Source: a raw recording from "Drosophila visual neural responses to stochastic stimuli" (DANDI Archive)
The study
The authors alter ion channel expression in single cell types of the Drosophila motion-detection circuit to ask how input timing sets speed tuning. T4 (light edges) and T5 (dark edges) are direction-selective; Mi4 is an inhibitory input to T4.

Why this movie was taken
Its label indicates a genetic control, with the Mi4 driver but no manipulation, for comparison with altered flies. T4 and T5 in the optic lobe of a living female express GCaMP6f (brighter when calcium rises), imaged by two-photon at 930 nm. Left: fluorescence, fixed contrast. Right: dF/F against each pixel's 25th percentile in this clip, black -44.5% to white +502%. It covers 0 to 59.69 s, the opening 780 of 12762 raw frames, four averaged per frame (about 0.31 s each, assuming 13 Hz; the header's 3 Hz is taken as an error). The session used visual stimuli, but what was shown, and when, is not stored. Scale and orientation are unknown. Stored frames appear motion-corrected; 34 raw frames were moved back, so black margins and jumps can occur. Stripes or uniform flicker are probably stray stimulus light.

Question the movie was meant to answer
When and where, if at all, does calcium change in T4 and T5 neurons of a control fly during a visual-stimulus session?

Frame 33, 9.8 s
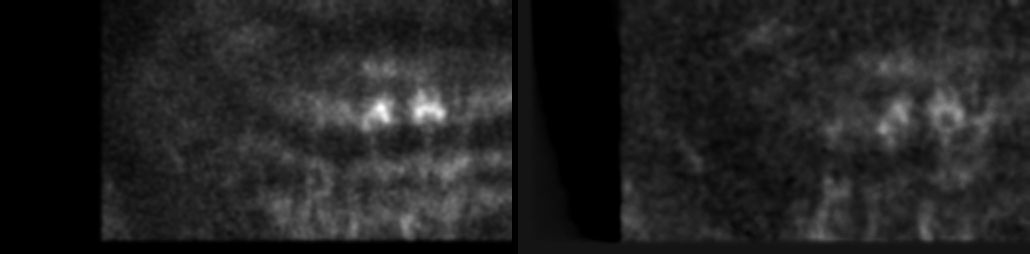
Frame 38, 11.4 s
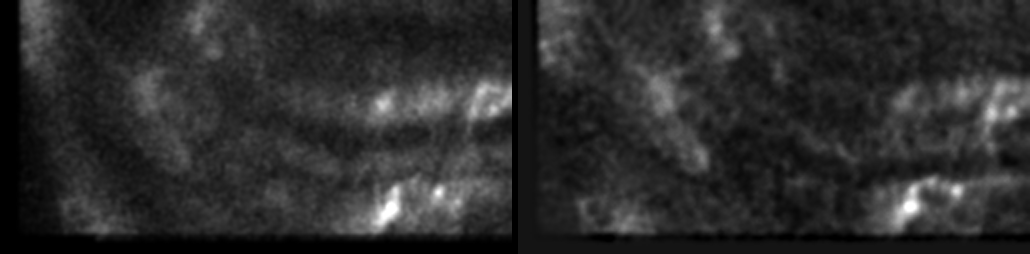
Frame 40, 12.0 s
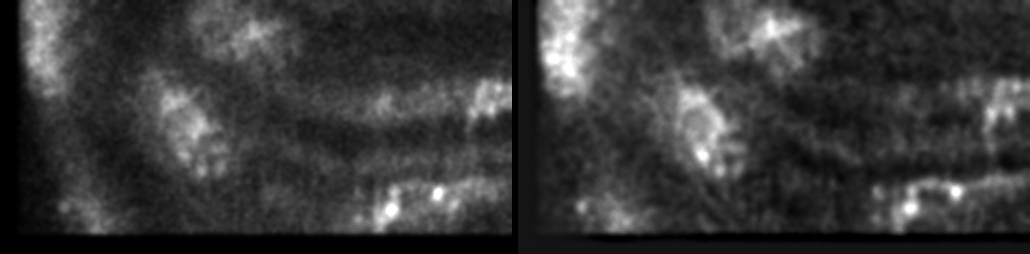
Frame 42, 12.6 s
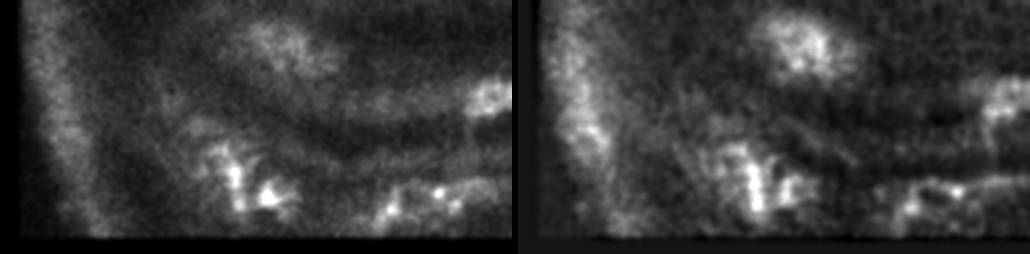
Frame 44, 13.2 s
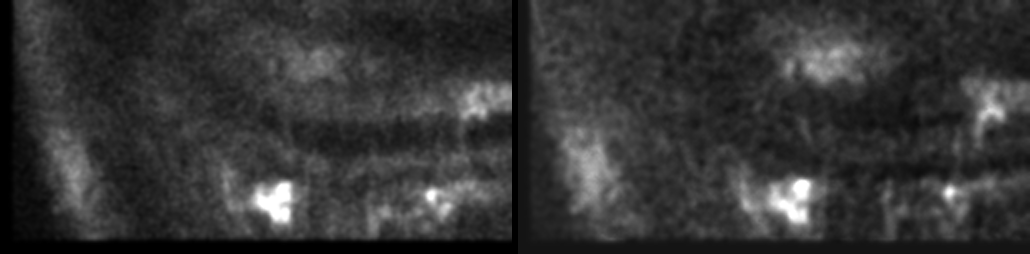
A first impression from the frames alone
The edge neuropil carries a front during light rises but not light falls, so it is probably the T4 dendritic layer. Seen: the edge band fills with calcium and its active zone slides at 11.4-13.2 s and again at 34.2-35.4 s, both while the diffuse background rises. The waves at 24.0-24.9 s and 46.2-47.7 s, during background falls, fill the curved neuropil strongly but leave the edge dim. Established: T4 dendrites in the innermost medulla layer favour light edges, and T5 dendrites in the lobula favour dark edges. Inference: the band is T4 dendrites, and the two fall-linked waves are mainly T5. This would let T4 and T5 be separated in a recording that labels both. The band carries fronts in both directions, as expected if dendrites of all four subtypes overlap there.

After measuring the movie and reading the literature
Edge strip favours brightening over dimming
In three flies whose two kinds of motion-detecting neuron both glow with calcium, a thin strip at the image edge lit up strongly in all six scene brightenings and weakly or not at all in six dimmings, which fits the input branches of the light-edge cells (T4).

Two tests that would settle this could not be run: aligning responses with a stimulus log, and imaging a T4-only or T5-only line. One result also narrows the claim: a weak band signal appeared in 3 of 6 dimmings.

T4 neurons take their input in the innermost medulla layer and signal moving bright edges; T5 neurons take theirs in the lobula and signal moving dark edges. Both send axons to the lobula plate. In a fly with both types labelled, a band that is the medulla layer should favour bright edges.

It does. In three flies the band responded more in 6 of 6 background brightenings (0.35 to 1.75 dF/F) than in any dimming of the same fly (0.03 to 0.30). Three dimmings were within the quiet range. The others were 0.17 in this movie and 0.30 and 0.19 in the CT1-manipulated fly, a quarter or less of that fly's brightening responses.

In this movie the brightening response travels down the band the first time and up it the second, as expected where all four T4 subtypes overlap. At each of the two dimmings a large wave crossed the curved neuropil along the same path, once in each direction, while the band stayed near baseline. So the stimulus probably did not simply miss the band's part of the visual field. This paired test was done in one fly.

Processing could not have created the fronts. They travel, reverse, and survive two band trackers and a range of stray-light subtractions. Averaging four raw frames blurs their timing but cannot remove a response of this size in the dimmings. Each movie is only the opening minute of a longer session, with two brightenings and two dimmings. Stray light does account for most of the band's raised plateau, and may contribute to weak dimming signals.

The curved neuropil is not a dimming structure: its largest response came at the first brightening, and 58% of its dimming-active pixels also respond to brightening. It behaves like lobula plate, where T4 and T5 terminals mix.

I put 0.85 on the band being mainly T4 dendrites. Stimulus polarity, anatomical name and the T5 label for the dimming waves are inferred.

The biology is established: ON-preferring T4 and OFF-preferring T5, and mixed recordings already split by edge polarity. The source paper could not be opened. What remains is a practical landmark.

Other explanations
(1) Stray light, projection or movement artefact: cannot make the fronts, which travel, reverse, and survive two trackers and subtraction gains 0.7-1.3. It explains most of the plateau and may explain weak fall signals. About 0.02 for the main effect.
(2) Band not stimulated in falls because dark edges crossed a different part of the visual field: mostly excluded in the main movie, where 2 of 2 falls swept the same curved-neuropil path; not tested this way in the other two flies. About 0.05.
(3) Fall response hidden by image shifts: tracked fall-1 traces never exceed 0.02 or 0.07. About 0.02.
(4) Another ON-preferring structure, such as leaky expression in other neurons or a cell-body layer: not excluded without single-type lines; the band appears with Mi4 and CT1 second-driver labels. About 0.05.
(5) T5 dendrites in the lobula: needs the stray-light polarity to be inverted. About 0.01.

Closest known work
Nearest: PMC7069908 (opened), a review showing Maisak et al. 2013. T4 cells respond to moving ON edges with little or no OFF response, T5 the reverse; T4 connects medulla layer 10 to lobula plate. Same: polarity rule and layer. Differs: single-type lines and logged edges.
PMC13211874 (opened): GCaMP6f in T4 and T5; axon-terminal regions sorted by responses to ON and OFF edges in four directions. Same: splits T4 from T5 in one recording by edge polarity. Differs: lobula plate terminals.
PMC8371135 (opened): T5 dendrites recorded in the lobula with GCaMP6f. Differs: T5 only.
PMC5582866 (opened) and PMC4978522 (opened): T4 dendrites in medulla, T5 in lobula, four subtypes; recordings in lobula plate.
PMC5047565 (opened): lobula plate terminals only. PMC7240302 (opened): the words searched for were not found.
Left as new: only the practical use of this band as a T4-biased landmark in unlogged mixed recordings.

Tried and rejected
An untracked window gave main fall-1 values of 0.4-1.2 in some rows; it reached x 150 and could include the gap and curved neuropil, and band-only tracking removed them. Untracked rows in the other flies also reached 0.82 and 1.10 in fall 1 and 1.24 in fall 2; with tracking, the largest fall segments were 0.17 (rec_15983166) and 0.58 (rec_15983311), so the last is reduced but not removed. Strands as axon markers: bottom strands respond to rise 1 (1.22) and both falls (1.07, 0.82), gap fibres to rises (1.33, 0.29) and falls (0.55, 0.26); rejected as evidence. Band plateau as calcium: most matches stray light.

